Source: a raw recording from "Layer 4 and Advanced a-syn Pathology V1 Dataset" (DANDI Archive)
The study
Alpha-synuclein preformed fibrils, which seed Lewy-like aggregates, were injected into mouse primary visual cortex (V1). Neuronal calcium was then imaged in living mice: layer 4 at 3-6 months after injection, and another mouse line at an advanced stage.

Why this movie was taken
It is one of many runs, spontaneous or with visual stimulation, collected to follow V1 activity after injection. This is a visual stimulation run (labelled DG, read as drifting gratings) in Scnn1a-Cre:GCaMP8s mouse 1238 at 5 months. Stimulus times are not stored, and the file does not say whether the mouse got fibrils or was a control. Two-photon imaging of GCaMP8s, targeted mainly to layer 4 excitatory neurons; it brightens when they fire and does not label aggregates. Left: fluorescence, fixed contrast. Right: dF/F above each pixel's 30th percentile in this clip, black 0% to white +70%; fine speckle is noise, embossed edges are tissue motion. The clip runs 0-59.6 s in 150 frames of 0.4 s, each averaging 4 raw frames (10 Hz; raw frames 520-1119 of 1500), so fast events are blurred. Frames were rigidly aligned, downsized and smoothed. Scale not recorded; orientation may be rotated or mirrored. The excerpt was not chosen for its content and may be uneventful.

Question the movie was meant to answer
Which labelled cells, if any, change in calcium signal during the run, when and where, and are any changes shared between cells?

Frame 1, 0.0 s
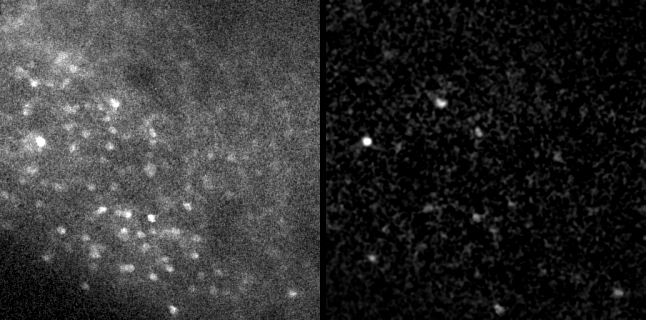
Layer 4 excitatory neurons are the main cortical entry point for visual signals: thalamic axons drive them, neighbouring layer 4 cells amplify that drive, local interneurons restrain it, and they pass it on, largely to layer 2/3. In healthy mouse V1, many respond selectively to a grating's orientation or direction, so each grating normally recruits only a subset of cells. When a neuron spikes, calcium enters through voltage-gated channels and binds GCaMP8s, making the soma brighten quickly and fade more slowly. The experiment asks whether seeded alpha-synuclein, which can disturb synapses, alters this activity, but this animal's treatment is unknown and aggregates are unlabelled.

The network is sparsely active as the clip opens, 52 s into the run. Dozens of somata are visible in a broad band, yet only one is strongly elevated, reaching the top of the dF/F range, with a second cell clearly raised nearby and a handful weakly so, including cells near the far edge of the band. Most other bright somata are near their own baseline, so their brightness probably reflects indicator level or resting calcium rather than current firing. The active cells are scattered among quiet neighbours, which fits selective recruitment, but spontaneous firing is equally possible without stimulus times.

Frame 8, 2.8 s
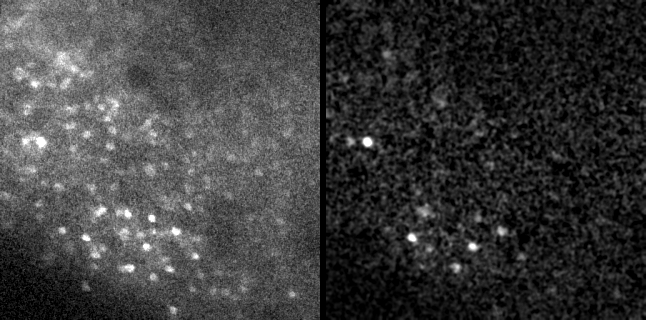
The active set has turned over: the second-strongest cell of the opening fades after 0.4 s, and the weakly raised far-edge cells fall to near baseline, while a new group switches on in the lower cluster of somata. One cell there is rising at 1.6 s and strong by 2.0 s. Another goes from near baseline to strong between those two frames, and both stay high through 2.8 s. Weaker neighbours then join, as does a cell beside the persistently active one. Higher in the band, a cell peaks near 1.6 s and fades within about a second.

Such near-coincident onsets among still-quiet neighbours suggest shared input, perhaps thalamic drive from a grating those cells prefer, amplified by recurrent layer 4 excitation. A spontaneous event could look the same. The original strong cell stays at the display ceiling throughout. GCaMP8s normally decays in well under a second after brief firing, so this cell is probably still spiking, although clipping hides its fluctuations.

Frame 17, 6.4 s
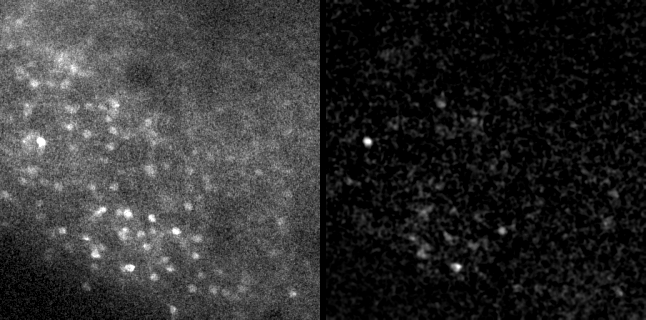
The lower-cluster group reaches its fullest recruitment and then falls apart cell by cell. Two weaker members become strong by 3.2 s, so by 4.0 s about five cells there are raised together, along with the neighbour of the persistently active cell. They then drop out in sequence. One of the first two cells is already waning at 3.2-4.0 s and is near baseline by 4.8 s, when a late joiner has also dimmed sharply. The other early cell fades from 4.8 to 5.6 s, and the second late joiner is nearly gone by 6.4 s.

GCaMP8s clears too quickly to account for these second-scale differences, so the cells probably stopped firing at different times. A common drive that ended or weakened, with cell-specific adaptation and inhibition, could produce this, as could a spontaneous episode. At 6.4 s the late joiner that dimmed early is bright again without most of its former partners, so its firing is not locked to the group. The original cell remains strongly elevated, outlasting the episode.

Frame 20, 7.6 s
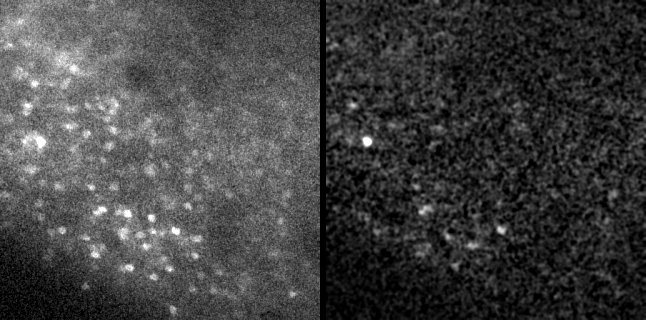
The brief return of the lower cluster's late joiner tapers off: it is strong at 6.4 s, weakens through 6.8 and 7.2 s and is only weakly raised by 7.6 s. Since GCaMP8s normally clears faster than this, the neuron probably reduced its firing over more than a second. Other cluster cells stay modestly raised and two of them brighten slightly by 7.6 s, so the cluster has not gone silent, but its earlier shared recruitment does not return. The original strong cell stays at the display ceiling, and a nearby cell rises to a moderate level at 7.2-7.6 s.

Meanwhile, a weak, diffuse rise of roughly 9% spreads through the tissue between somata. This is probably summed calcium in dendrites and axons, the neuropil, which often follows broad input or arousal; in layer 2/3 of mouse V1 it follows gratings more reliably than neighbouring somata do (PMC5519560). Quiet somata keep their contrast against their surroundings as it rises, so a focal shift is unlikely to explain it.

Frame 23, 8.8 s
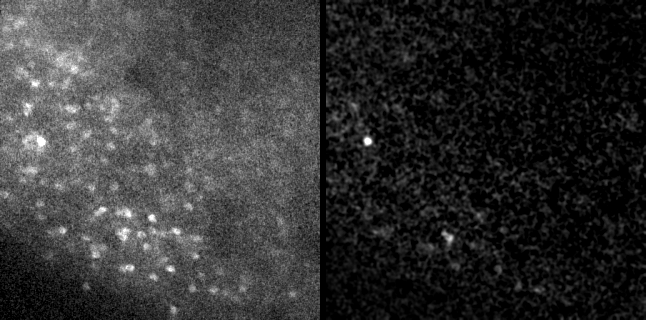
Broad activity in the field subsides: the diffuse signal between somata falls stepwise from 7.6 to 8.8 s, while the raised lower-cluster cells drop out. The brightest of them weakens at 8.0 s and has largely faded by 8.4 s, along with another raised member. The moderate rise near the persistently active cell, seen at 7.6 s, has weakened by 8.0 s, so it did not develop into a sustained response.

Neuropil and somata falling together fit a waning shared input, such as thalamic drive or arousal, which leaves dendrites and axons less active. The quiet somata stay in place and lose little contrast during the fall, so a change of focus is the weaker explanation.

Against this decline, one lower-cluster neuron that had been weakly raised brightens clearly between 8.4 and 8.8 s while most neighbours stay quiet, probably a cell-specific burst. The original strong cell remains at the display ceiling, so its elevated calcium does not follow the field-wide fall.

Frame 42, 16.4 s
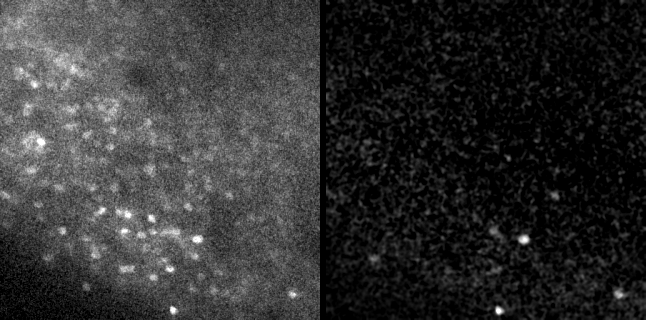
The active set hands over. After a lull at 9.2 s broken only by a brief response on the cluster's flank at 10.0 s, layer 4 recruits a group together: as diffuse signal rises at 11.2 s, several lower-cluster cells brighten, and by 11.6 s a neuron below the cluster, beside the tissue's dark margin, has jumped to the ceiling and an isolated cell outside the cluster is raised. The early cluster cells fade within about a second while another becomes strong at 12.0-12.4 s. The below-cluster neuron holds the ceiling through 16.4 s as its partners drop out.

A second wave follows: a cluster-edge cell switches on strongly at 14.4 s, and by 15.2 s a flank neuron and the isolated cell flare. Diffuse signal peaks again at 14.8 s. Somata and neuropil rising together suggest a shared drive, with each cell's own input setting its duration; successive gratings could do this, but so could spontaneous activity.

The original strong cell declines unevenly, rebounding with each wave before reaching near baseline by 16.4 s. Its rebounds suggest that it shares some of this drive, and its fall shows that it was not fixed in a high-calcium state; adaptation, inhibition or waning input could end its firing.

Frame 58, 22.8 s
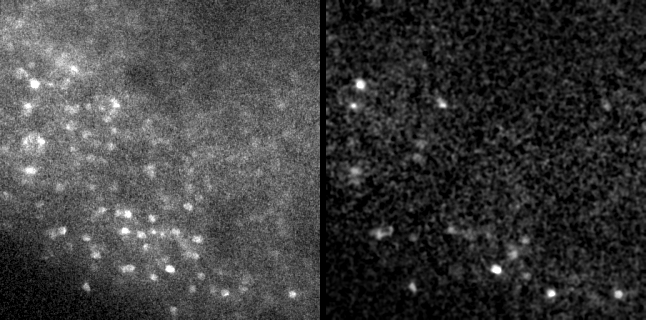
The network goes through a near-silent lull, then reactivates more widely than before, now including the upper band. The cluster-edge cell is nearly at baseline by 17.6 s, and the below-cluster neuron is fading, weak by 18.4 s. A neuron on the band's outer side then switches on at 18.0 s and stays raised through 22.8 s, although weaker at 21.6 s, while different lower-cluster cells take turns. A far neuron well beyond the cluster is raised from about 16 s onward, dipping at 17.6 s and flaring at 18.4 and again at 22.8 s, so it keeps firing across both lulls.

After a second lull at 21.6 s, three more upper-band neurons, one lower-cluster cell and a previously quiet neuron beyond the cluster become strong within about a second, by 22.8 s. Diffuse signal rises too, as it did around 20.0 s. Shared recruitment across distant cells suggests broad drive, perhaps a grating or an arousal change, with local selectivity deciding who fires. The tissue does not shift as the cells light up and quiet somata keep their contrast, so movement or focus is unlikely to have produced this.

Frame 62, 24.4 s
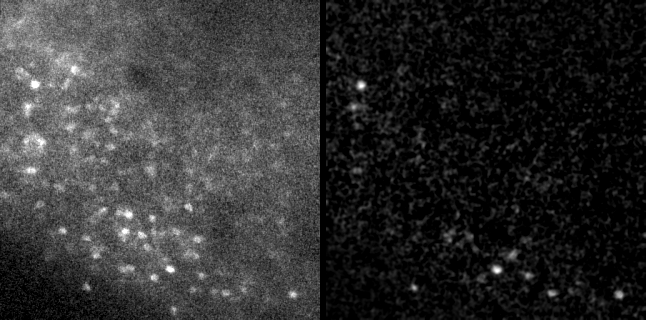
The broad recruitment of 22.8 s winds down cell by cell, leaving a few neurons still firing. In the upper band, the neuron farthest toward the dark-margin side of the field's top stays strong throughout, while its close neighbour weakens to a faint signal by 24.4 s. A third, more distant upper-band cell is strong through 23.2 s, then fades to baseline by 24.4 s. The brightest lower-cluster cell stays near the ceiling until 24.0 s and eases only slightly. Of the two strong neurons beyond the cluster, the nearer drops sharply after 23.6 s, while the farther remains moderately raised.

These staggered endings again suggest that a shared drive started the episode while cell-specific input, adaptation and inhibition set its duration. A weak neighbour of the brightest cluster cell becomes clearer at 23.2-23.6 s, a late, modest recruitment. Diffuse signal is lower by 24.4 s, consistent with waning network input or a focal change. The flank patch that vanishes within 0.4 s is edge-shaped, so it may have been motion.

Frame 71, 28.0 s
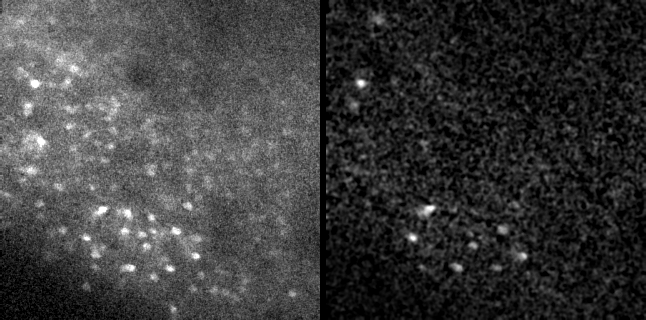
The lower cluster hands its activity from one set of neurons to another. The earlier episode finishes first: its brightest cell fades between 24.4 and 25.6 s, and the neurons beyond the cluster weaken to near baseline by 26.8 s. After this brief quiet, two cells on the cluster's opposite flank are both strong by 26.4 s, with a third modestly raised. One flank cell climbs further to 27.2 s, while the other dips and is bright again by 28.0 s, when several more cluster cells have joined. Similar onsets with different later time courses suggest a new shared input, perhaps another grating, shaped by each cell's own drive and local inhibition; spontaneous activity remains possible.

In the upper band, the strong cell keeps firing across the handover, so it is not tied to either cluster group, while its close neighbour rebounds at 24.8 s and then fades. Diffuse signal rises from 26.8 s, fitting wider neuropil activity, although a focal change could contribute to it and to the weaker late cells.

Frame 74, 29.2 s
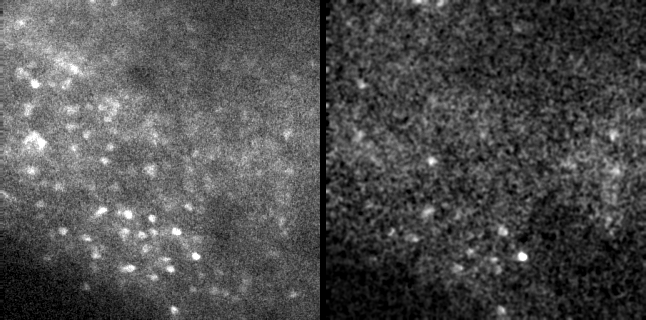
The flank group's shared episode breaks up while one cluster neuron escalates, and then signal rises across nearly the whole field. One flank cell weakens at 28.4 s and is only weakly raised by 28.8 s, while the other stays strong until 28.8 s, then fades. Over the same period, a neuron on the cluster's opposite side climbs from moderate to the display ceiling and stays there, probably through increased cell-specific drive. The long-active upper-band cell steps down from 28.8 s but is still moderately raised at 29.2 s.

Diffuse signal creeps up from 28.0 to 28.8 s, then jumps from about 9% to 15% by 29.2 s, most strongly in the sparsely labelled tissue on the far side, where two faint spots appear. A mid-band cell and a neuron below the cluster also brighten. Its patchy spread across the tissue does not look like stray light, and broad neuropil activation, as with arousal or running, would fit. The tissue has also been displaced sideways since 28.0 s, farthest at 29.2 s, so the mouse probably moved; movement could accompany arousal and also distort weak signals. The faint new spots and structures at the field's top edge may be cells displaced into view or focus rather than firing.

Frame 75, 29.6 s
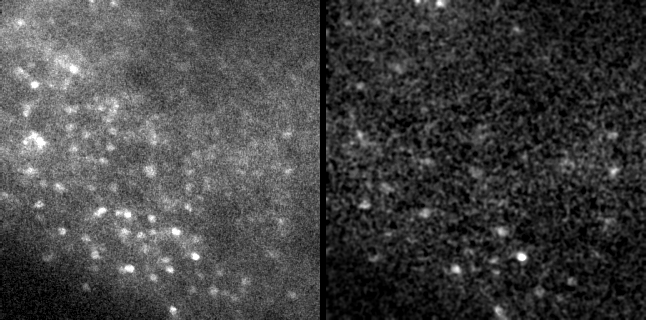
The field-wide surge is brief: diffuse signal falls across almost the whole field within 0.4 s, while the cluster neuron at the display ceiling stays there. That cell is probably still spiking on its own strong drive rather than following the surge. A short burst of neuropil activity could decay this fast with GCaMP8s, but so could a passing tissue movement. The structures at the field's top edge persist and one brightens, so the tissue has probably not returned to its earlier position.

Individual cells diverge. The mid-band neuron falls to near baseline, ending a brief response, while a cell on the cluster's opposite flank goes from weak to strong. The neuron below the cluster remains raised. Of the two far-side spots, one dims and the other persists, which could be a cell staying active or simply remaining in focus. Several new weak spots in the band and beyond the cluster are equally ambiguous during this movement.

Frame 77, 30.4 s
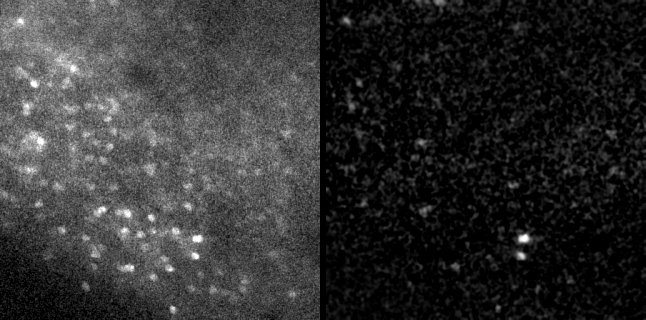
The network narrows to a pair of adjacent neurons as the field-wide activity ends. Beside the cluster cell at the display ceiling, a neuron barely visible at 29.6 s switches on strongly by 30.0 s and reaches the ceiling by 30.4 s, while its partner eases slightly. It rises as most of the field falls, so a field-wide focal shift does not explain it; new spiking is more likely. Starting at least a second after its partner, it may share local input or receive recurrent excitation from it, but proximity alone cannot show a connection.

Elsewhere, the opposite-flank cell weakens at 30.0 s and is almost at baseline by 30.4 s, and the neuron below the cluster fades too. Another cluster cell brightens briefly at 30.0 s, then dims. Diffuse signal, the far-side spot and the top-edge structures decline together, fitting tissue settling back as well as waning neuropil activity. A modestly raised spot near an upper corner persists from 30.0 s, but could reflect either firing or focus.

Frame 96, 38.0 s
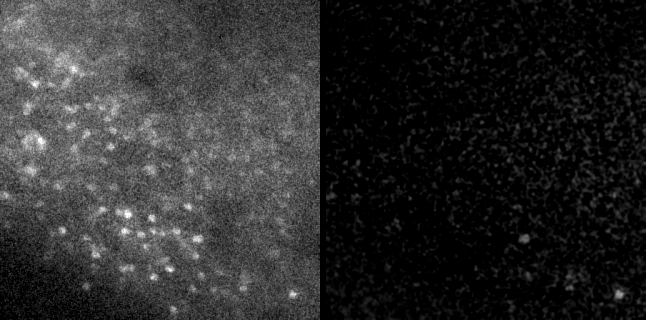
The adjacent pair stops firing, and activity passes to single neurons that fire at different times. The cell that started first drops sharply by 30.8 s and is near baseline by 31.6 s. Its later-starting partner is still at the ceiling at 30.8 s, moderately raised at 31.6 s and weak by 32.8 s. The pair therefore hands over rather than firing as a unit: one cell's activity overlaps the start of the other's for only about half a second, so any shared input was only part of each cell's drive.

A neuron well beyond the cluster is strong at 31.6 s, one just below the pair reaches the ceiling at 32.8 s, and a mid-band neuron flares at 33.2-34.0 s. All are weak by 34.4 s, when diffuse signal is also very low. From 35.2 s the far neuron is strong again, the one below the pair moderately raised, and a cell at the cluster's upper edge joins as diffuse signal rises across the field. Broad input or arousal could reactivate them together. By 38.0 s this has waned, leaving the far neuron moderately raised and the pair's later-starting cell weakly active again, so its silence was not lasting.

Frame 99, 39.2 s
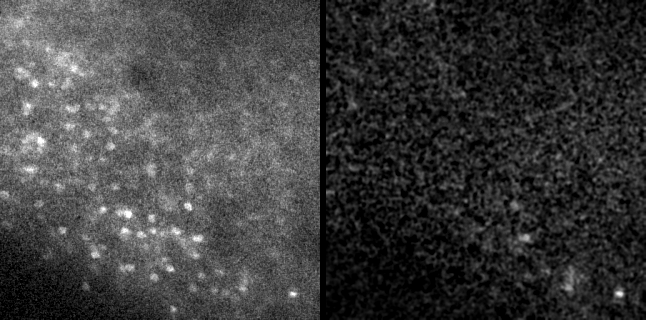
The far neuron beyond the cluster strengthens before a broader rise reaches the field. It climbs from moderately raised at 38.0 s to strong at 38.4 s and stays raised through 39.2 s, so it is probably firing again on its own drive rather than following the later field-wide change. The pair's later-starting cell behaves differently: it fades at 38.4 s, is weakly raised at 38.8 s and recovers to a moderate level by 39.2 s, which fits intermittent spiking. Its neighbour in the pair stays silent throughout, so the two are not tied together.

By 39.2 s, diffuse signal has risen across most of the field within one frame, with a weak response in the cell at the cluster's upper edge. This resembles the combination at 35.6 s, so a recurring broad input or arousal change could be recruiting the neuropil and these cells together. A few somata look flattened at 39.2 s, but the field as a whole is not displaced, so movement is at most a small contributor. The streaky patch between the cluster and the far neuron remains ambiguous, although it was already faintly raised at 38.8 s.

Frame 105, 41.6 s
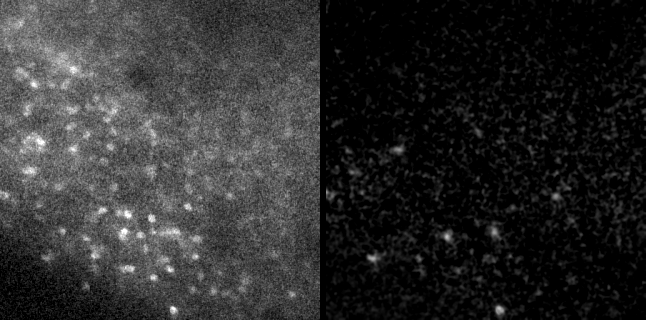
The network replaces its active set again. The far neuron beyond the cluster winds down first, from strong at 39.6 s to weak by 40.8 s and near baseline by 41.6 s. The pair's later-starting cell is almost silent by 40.4 s, and the cluster's upper-edge cell, strongest at 39.6-40.0 s, fades soon after. Their staggered decline as diffuse signal falls fits a waning shared input. The streaky patch disappears too, leaving its origin unclear.

A different cluster neuron then jumps from near baseline to the ceiling between 40.4 and 40.8 s, stays there at 41.2 s and drops to moderate by 41.6 s, probably a burst lasting about a second. While it is still at the ceiling, at 41.2 s, diffuse signal rebounds and the below-cluster neuron and an isolated far-side neuron switch on, with flank and mid-band cells following by 41.6 s. Their onset with the neuropil suggests a shared input, such as a new grating or a spontaneous network event. Diffuse signal then collapses at 41.6 s while these cells stay raised, so their firing outlasts the broad rise. One cluster rise overlaps smeared somata, so movement may contribute there.

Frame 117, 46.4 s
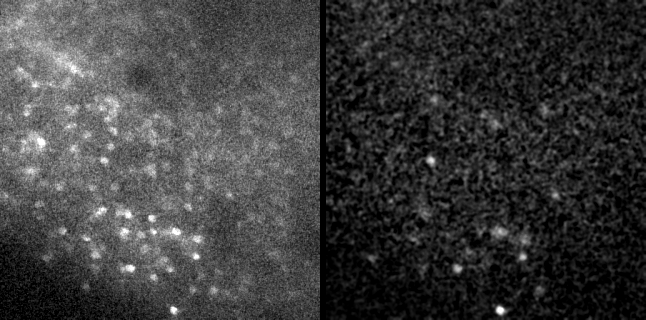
The network goes through a brief lull, then recruits cells across the band, cluster and far-side tissue. Several cells raised at 41.6 s (mid-band, far-side, dark-margin flank and below-cluster) dim at 42.4 s, as diffuse signal nearly vanishes, then become stronger by 43.2-44.0 s. Their joint return suggests shared input, such as a grating or spontaneous network drive. The below-cluster, flank and isolated far-side neurons were also active together at 11.6-15.2 s, so part of an earlier set is being recruited again; these cells may prefer similar input, although one repeat cannot show it.

The cells then diverge. The mid-band neuron reaches the ceiling at 43.2 s and fades from 44.8 s, just as a neighbour becomes strong and stays raised through 46.4 s. A cell on the band's far-side edge peaks at 44.0 s and wanes, while a cluster-flank cell is strong by 44.8 s. The below-cluster neuron holds at the ceiling from 43.2 s, so it is probably spiking repeatedly.

Diffuse signal falls at 45.6 s and rises at 46.4 s without reviving most faded cells, so the neuropil and these somata are only loosely coupled. The field is not displaced at 46.4 s, which favours a real neuropil rise over movement.

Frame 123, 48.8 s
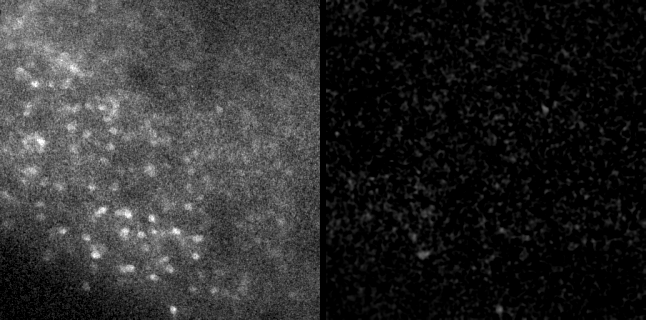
The shared episode ends in two steps: cells first drop out or join individually, then the remaining group goes quiet almost together. The mid-band neighbour stops first, falling from strong at 46.4 s to weak by 47.2 s, while a cell at the cluster's upper edge, on the dark-margin side, rises by 46.8 s and stays raised to 48.0 s. A lower-cluster neuron climbs to the ceiling at 47.2 s, holds near it at 47.6 s, then eases. The below-cluster neuron has already come off its plateau by 46.8 s, probably because its firing rate dropped.

From 48.0 to 48.8 s these cells and the opposite-flank group fall together, and diffuse signal drops from about 9% to under 2%. GCaMP8s can clear this fast, so a shared drive may have ended, such as a grating turning off or network excitation collapsing. The tissue is not displaced during the fall, so real quieting is more likely than movement. One cluster cell remains weakly raised, and the below-cluster neuron is barely so.

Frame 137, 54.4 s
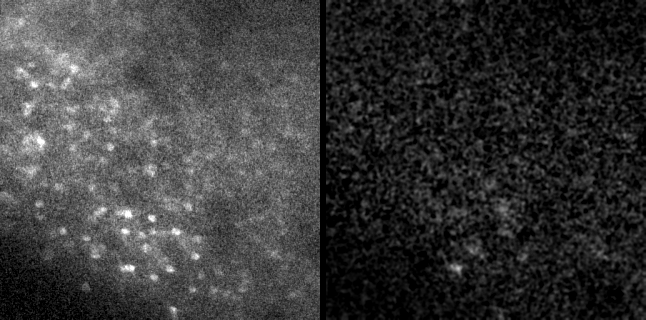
The network stays in its longest lull so far, with no strongly active neuron at any sampled moment from 48.8 to 53.6 s. The last weakly raised cluster cell is at baseline by 49.6 s, and the below-cluster neuron by 50.8 s. Only faint responses interrupt the quiet, including an opposite-flank cell at 49.6 and again at 51.6 s. Many somata remain visible near their own baselines, so this is low firing rather than loss of cells.

Diffuse signal rises and falls repeatedly, nearly vanishing at 50.8 and 53.6 s. The modest rise at 52.4 s recruits no strong cell, so it may be subthreshold-level network drive, arousal-related neuropil activity or a focal change.

By 54.4 s diffuse signal has returned, and two lower-cluster neurons become moderately raised, with fainter patches on the flank. This could begin a new shared episode, driven by a grating or spontaneously, but some somata are streaked, so movement may contribute, particularly to the patches.

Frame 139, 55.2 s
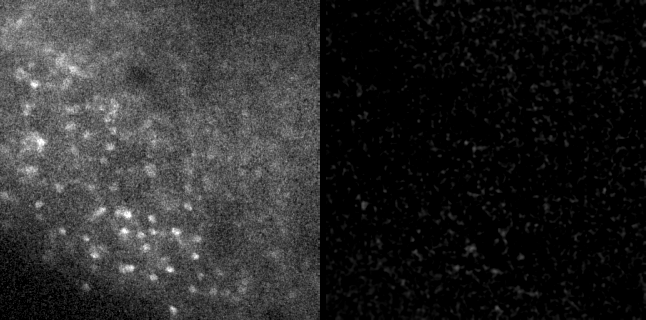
The possible new episode fails to build, and the network drops back into its lull. The brighter of the two lower-cluster neurons raised at 54.4 s weakens by 54.8 s and is nearly at baseline by 55.2 s, while its neighbour stays only faintly raised and the flank patches fade. Diffuse signal falls in the same two steps and almost vanishes, so the 54.4 s rise was not the start of wider recruitment, at least by 55.2 s.

Somata and neuropil declining together fit a brief, weak input that layer 4 did not amplify into sustained firing, perhaps because recurrent excitation stayed too low or inhibition contained it. A focal change could also explain the loss of such small signals, since upper-band somata blur by 55.2 s. One cell near the dark margin is weakly raised at 54.8 s and dims again, at most a brief, isolated response. The lower-cluster somata remain visible at baseline, so the cells are quiet rather than lost from view.

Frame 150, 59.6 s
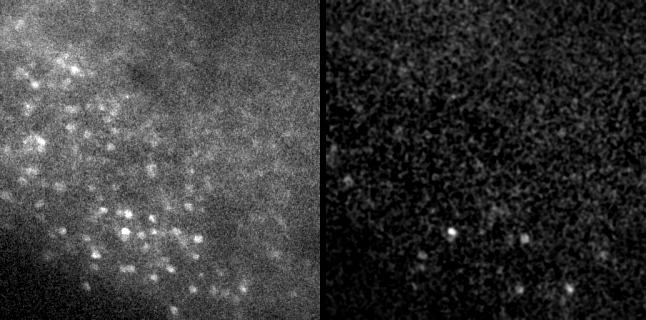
Layer 4 comes out of its lull of roughly nine seconds through a few scattered neurons rather than a field-wide surge. A weak rise in several lower-cluster cells and diffuse signal at 56.0 s is mostly gone by 56.8 s, another input that fails to build. One central cluster neuron then climbs from weak at 57.6 s to strong by 58.4 s and stays near the ceiling through 59.6 s. GCaMP8s rises much faster than this, so the cell's firing rate probably increased over about a second and then held.

A dark-margin-side cluster neuron peaks around 57.6-58.0 s and wanes as its neighbour strengthens. A cell beyond the cluster is moderately strong at 58.0 s, dips and recovers, and an opposite-flank cell joins by 58.8 s. The first of these cells activate while diffuse signal is still low, so a focal shift or broad arousal is unlikely to have started the episode. A new grating or spontaneous recurrent activity could have done so. The clip ends with the episode unfinished; nothing in it reveals whether alpha-synuclein altered this activity.

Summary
Layer 4 neurons combine thalamic drive with local excitation and inhibition; GCaMP8s reports their spiking-related calcium. Activity here stayed sparse and kept changing hands. One neuron was at the display ceiling from 0 to 8.8 s and near baseline by 16.4 s, while about five lower-cluster cells rose together around 4.0 s and then dropped out individually. Other sets followed from 11.2 to 16.4 s and, across the upper band and cluster, at 22.8 s. At 29.2 s diffuse signal surged across the field while the tissue was displaced sideways, so the mouse probably moved; one cluster neuron remained at the ceiling, and an adjacent cell joined it from 30.0 s and outlasted it. Widespread recruitment at 43.2-48.0 s, which reused several cells of the 11.6-15.2 s set, collapsed by 48.8 s. A roughly nine-second lull followed, with weak rises at 54.4 and 56.0 s that did not build. Scattered cells reactivated from about 58.0 s. Overlapping input, local selectivity, adaptation and inhibition could explain this pattern.

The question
The movie answers this partly. Many individual cells clearly change, mostly in the lower cluster, with others in the upper band, below the cluster and beyond it. Examples are the single strong cell at 0.0 s, the cluster-edge and below-cluster neurons at 16.4 s, and the central cluster neuron at 59.6 s. Some changes are shared: near-coincident onsets at 1.6-4.0, 11.2-11.6, 22.0-22.8 and 41.2-44.0 s, and the joint fall at 48.0-48.8 s. Sharing is partial because durations differ. Most diffuse rises come without tissue displacement or loss of soma contrast, so they are probably neuropil activity; the 28.0-30.0 s surge is confounded by movement. Without stimulus times or treatment, neither grating responses nor an alpha-synuclein effect can be identified.

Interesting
First, one neuron stayed elevated for at least 8.8 s while group episodes came and went. It may have unusually strong input or high excitability. I am confident of the elevation, less so of its cause; unclipped traces, repeated runs and fibril-control comparisons, with aggregates stained afterwards, would test it.

Second, two adjacent neurons overlapped at 30.0-30.4 s: the second switched on about 2 s after the first began to climb, and stayed on about a second longer. At 38.0-40.0 s only the second fired. They could share input or be connected, but their independence later argues against tight coupling. Confidence in the sequence is high, in a connection low; trial-by-trial correlations, then stimulating one cell while recording the other, could test this.

Third, the diffuse signal leans towards a cycle of about 4 s. The rhythm is weak here, where a 3 s component is about as strong, but clearer in another grating run from this mouse and absent from its spontaneous run a month earlier. Gratings arriving every 4 s could pace the network in this way, although grating runs from two other mice do not show it clearly. Confidence is low to moderate; stimulus timestamps, with pupil and running records, would settle it.

